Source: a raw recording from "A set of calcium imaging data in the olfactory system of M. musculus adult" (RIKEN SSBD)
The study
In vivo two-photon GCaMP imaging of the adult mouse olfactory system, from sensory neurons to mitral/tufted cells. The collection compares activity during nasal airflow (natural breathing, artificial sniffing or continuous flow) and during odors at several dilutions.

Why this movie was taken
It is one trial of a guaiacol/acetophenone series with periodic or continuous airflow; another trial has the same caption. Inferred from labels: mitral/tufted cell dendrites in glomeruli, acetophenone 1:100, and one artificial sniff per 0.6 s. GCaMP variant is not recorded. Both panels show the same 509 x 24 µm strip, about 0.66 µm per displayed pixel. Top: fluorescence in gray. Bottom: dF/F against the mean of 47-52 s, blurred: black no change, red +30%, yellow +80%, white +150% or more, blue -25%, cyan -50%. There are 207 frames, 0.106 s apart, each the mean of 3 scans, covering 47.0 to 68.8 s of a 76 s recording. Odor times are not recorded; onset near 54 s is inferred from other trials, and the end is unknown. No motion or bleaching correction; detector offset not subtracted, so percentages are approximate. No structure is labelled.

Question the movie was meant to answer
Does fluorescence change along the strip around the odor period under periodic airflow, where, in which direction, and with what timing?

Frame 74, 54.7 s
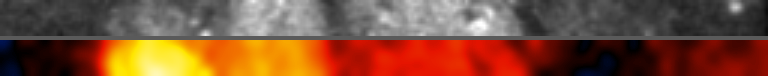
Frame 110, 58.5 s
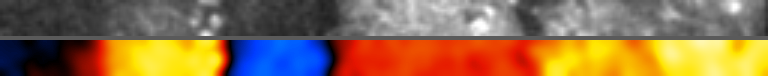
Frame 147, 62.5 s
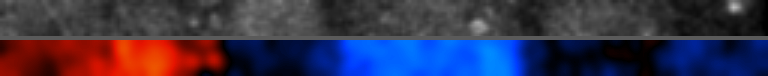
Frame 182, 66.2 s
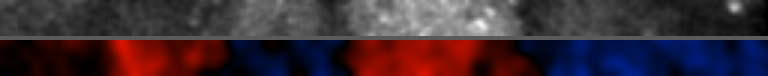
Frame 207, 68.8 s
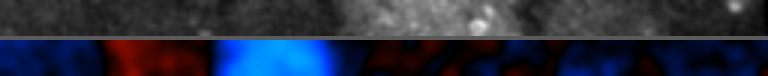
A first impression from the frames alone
Two odor-responsive glomeruli pulse together at the opposite phase after odor, and both wane slowly: clean air may be gating residual odor. Seen: after about 61 s the tufts beyond the neighbour, almost unmodulated before odor, pulse every 0.6 s. They do so together with the neighbour and opposite to the bright-spotted glomerulus (62.5 vs 62.6 s, 66.2 vs 66.3 s). Pulse height in both later shrinks, by 68.8 s. Notes: under steady airflow the pulses are absent and the tufts beyond stay only slightly raised. Inference: besides altered airflow sensitivity or early-sniff inhibition, each clean-air pulse could flush odor from the mucus, with desorbing odor driving receptors again between pulses. That one process would give the reversed phase, the newly acquired rhythm, its absence in steady flow and the slow loss. It does not by itself explain the neighbour's deep suppression, which would also need adaptation or inhibition.

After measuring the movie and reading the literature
An odor reverses one glomerulus's sniff timing
In two of two recordings of the same strip of a mouse's olfactory bulb, one spot that had pulsed with each artificial sniff of clean air pulsed near the opposite moment for at least seven seconds after an odor ended, and a nearly silent spot beside it gained the same late pulse; why is untested.

What cannot be tested comes first: there is no airflow trace, nasal odor measurement or receptor-terminal recording here, so the cause stays open.

What is seen is strong but narrow. Before odor, the bright-spotted glomerulus (D) and its neighbour (C) peak almost together at each sniff; a left region (A) and a right region (E) peak about half a cycle away. The tufts beyond the neighbour (B) have only a faint rhythm, no larger than that in a dark gap and possibly scattered light. During acetophenone B and C pulse with D. At odor offset their rhythm passes through a minimum and returns late. In both periodic trials, B and C are anticorrelated with D in 12 of 12 post-odor cycles, against 0 of 12 before and 0 of 7 during odor; all 16 sub-regions agree in each trial. D hardly shifts. None of four continuous-flow trials shows the rhythm. So of six regions, one reverses and one gains a late rhythm. Frame averaging, display scaling, motion and neighbour bleed do not explain this. All trials appear to be one strip of one animal.

The first reader's wording needs correcting. B's pulses decay smoothly (time constant about 10.8 s), but C's grow to about 50% near 64-65 s before shrinking. The late phase is not new: after odor B and C simply match A (median r 0.97-0.99), which held it before.

Steady flow offers a clue. After acetophenone B rests there at +26 to +45%, near its periodic troughs (+15 to +24%) and far below its peaks (+96 to +135%). Pauses seem to add activity. The afterglow in B is acetophenone-dependent; stronger guaiacol drive leaves none beyond about 63 s. Both facts suit residual odor flushed by clean air.

Several measurements speak against that account, or for another. A and E need no odor in this trial for the late phase. E and F are strongly odor-driven yet fall below baseline, and F has little clear rhythm. C's deep suppression and rise-then-fall need a further process. During guaiacol C dips to -39%, anticorrelated with D, so inhibition between glomeruli is plausible, although simple inhibition by D fails the steady-flow comparison. Flow-linked inhibition of lasting excitation (35-40%), residual odor (25-30%) and adaptation of C's airflow input (about 25%) are not separated.

The nearest paper opened (PMC6597857) reports clean-air-locked suppression and incomplete odor clearance; inverted post-odor ensembles are also known (PMC13066794). Left as new is the seconds-long reversal of sniff timing in one glomerulus, subject to the probable source paper, which could not be opened and may plot it.

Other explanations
1) Flow-linked inhibition or circuit gating of lasting excitation, no residual odor: about 35-40%. For: A and E already pulse late before odor and B/C join A at r 0.97-0.99; abrupt switch. Lateral inhibition is plausible in this strip: during guaiacol C dips to -39% and is anticorrelated with D (r -0.59, -0.48). Against the simplest form, D-driven inhibition: in steady flow D stays low (0.24-0.27 F, nearer its periodic 10th percentile of 0.20 than its 90th of 0.48-0.50), yet B sits near its troughs instead of its peaks.

2) Adaptation of C's own airflow input, unmasking an opposite input: about 25%. For: C's mean falls from about +50% to -55% and its pulse from 35% to 11% during odor, then reverses through a minimum. Against: B's mean stays raised and it had little input rhythm to lose.

3) Residual odor flushed by clean air: about 25-30%; evidence on both sides above.

4) Post-odor suppression of C imposed by B or D: disfavoured, because guaiacol drives B (about 750%) and D (about 200%) and C is near or above baseline afterwards. The guaiacol dips above mean it is not excluded during odor.

5) Leftover odor arriving late with each inhalation: disfavoured since B and C pulsed with D during odor in 7/7 cycles; not excluded.

6) Motion, scatter, frame averaging or display: <3% for the reversal in C; scatter may account for B's small pre-odor rhythm.

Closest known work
Nearest opened: PMC6597857 (Short & Wachowiak 2019, passages read). Same - mitral/tufted cells phasically suppressed by clean-air inhalation, and small post-odor transients attributed to incomplete odor clearance. Left as new - a glomerulus whose clean-air rhythm reverses for seconds after an odor, with a same-strip continuous-flow control.

PMC13066794 (passages read): persistent inverted post-odor glomerular responses in mouse, acetophenone among the odors; differs - ensemble sign, not within-sniff timing.

PMC8059884 (passages read): inhalation-locked drops in glomerular glutamate ascribed to clean air, and slow returns after offset; no post-odor reversal found.

PMC5179112 (passages read): model in which periglomerular inhibition phase-shifts mitral activity.

PMC4585128 (passages read): peripheral habituation over minutes, no phase.

PMC3398873 (passages read): artificial sniffing and continuous flow in rat, 1 s post-stimulus only.

PMC5719977, PMC3610170, PMC7335155 (passages read): background/adaptation, sniff-locked clean-air activity, odor antagonism; no reversal found.

PMC3761593 (odor afterimage): not available. Iwata 2017: not opened.

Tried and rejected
Tests run: tile-by-tile repeat (16/16 tiles in each trial), dark-gap scatter control, match to A; bleed-through and off-frequency controls; motion and column maps; steady-flow and guaiacol comparisons.

Rejected: motion; bleed as the main source of B's post-odor pulse; gradual phase drift; a rhythm not at sniff rate (peak 1.65-1.68 Hz). Disfavoured: simple D-driven inhibition; B/D-imposed post-odor suppression of C.

Withdrawn or narrowed: 'both reverse' (B's earlier rhythm may be scatter); 'both wane' (C first grows).

Averaging: each frame averages 3 scans and there are about 5.7 frames per cycle, which blurs peaks but affects all regions alike, so it cannot reverse C against D. dF/F scaling and blur cannot either: the tests used the gray panel. The 47-68.8 s excerpt hides how the rhythm ends.

Not possible: airflow trace, nasal odor, receptor terminals, guaiacol-periodic trial. All 10 searches found no report of this reversal; PMC6712207 was a wrong guess.

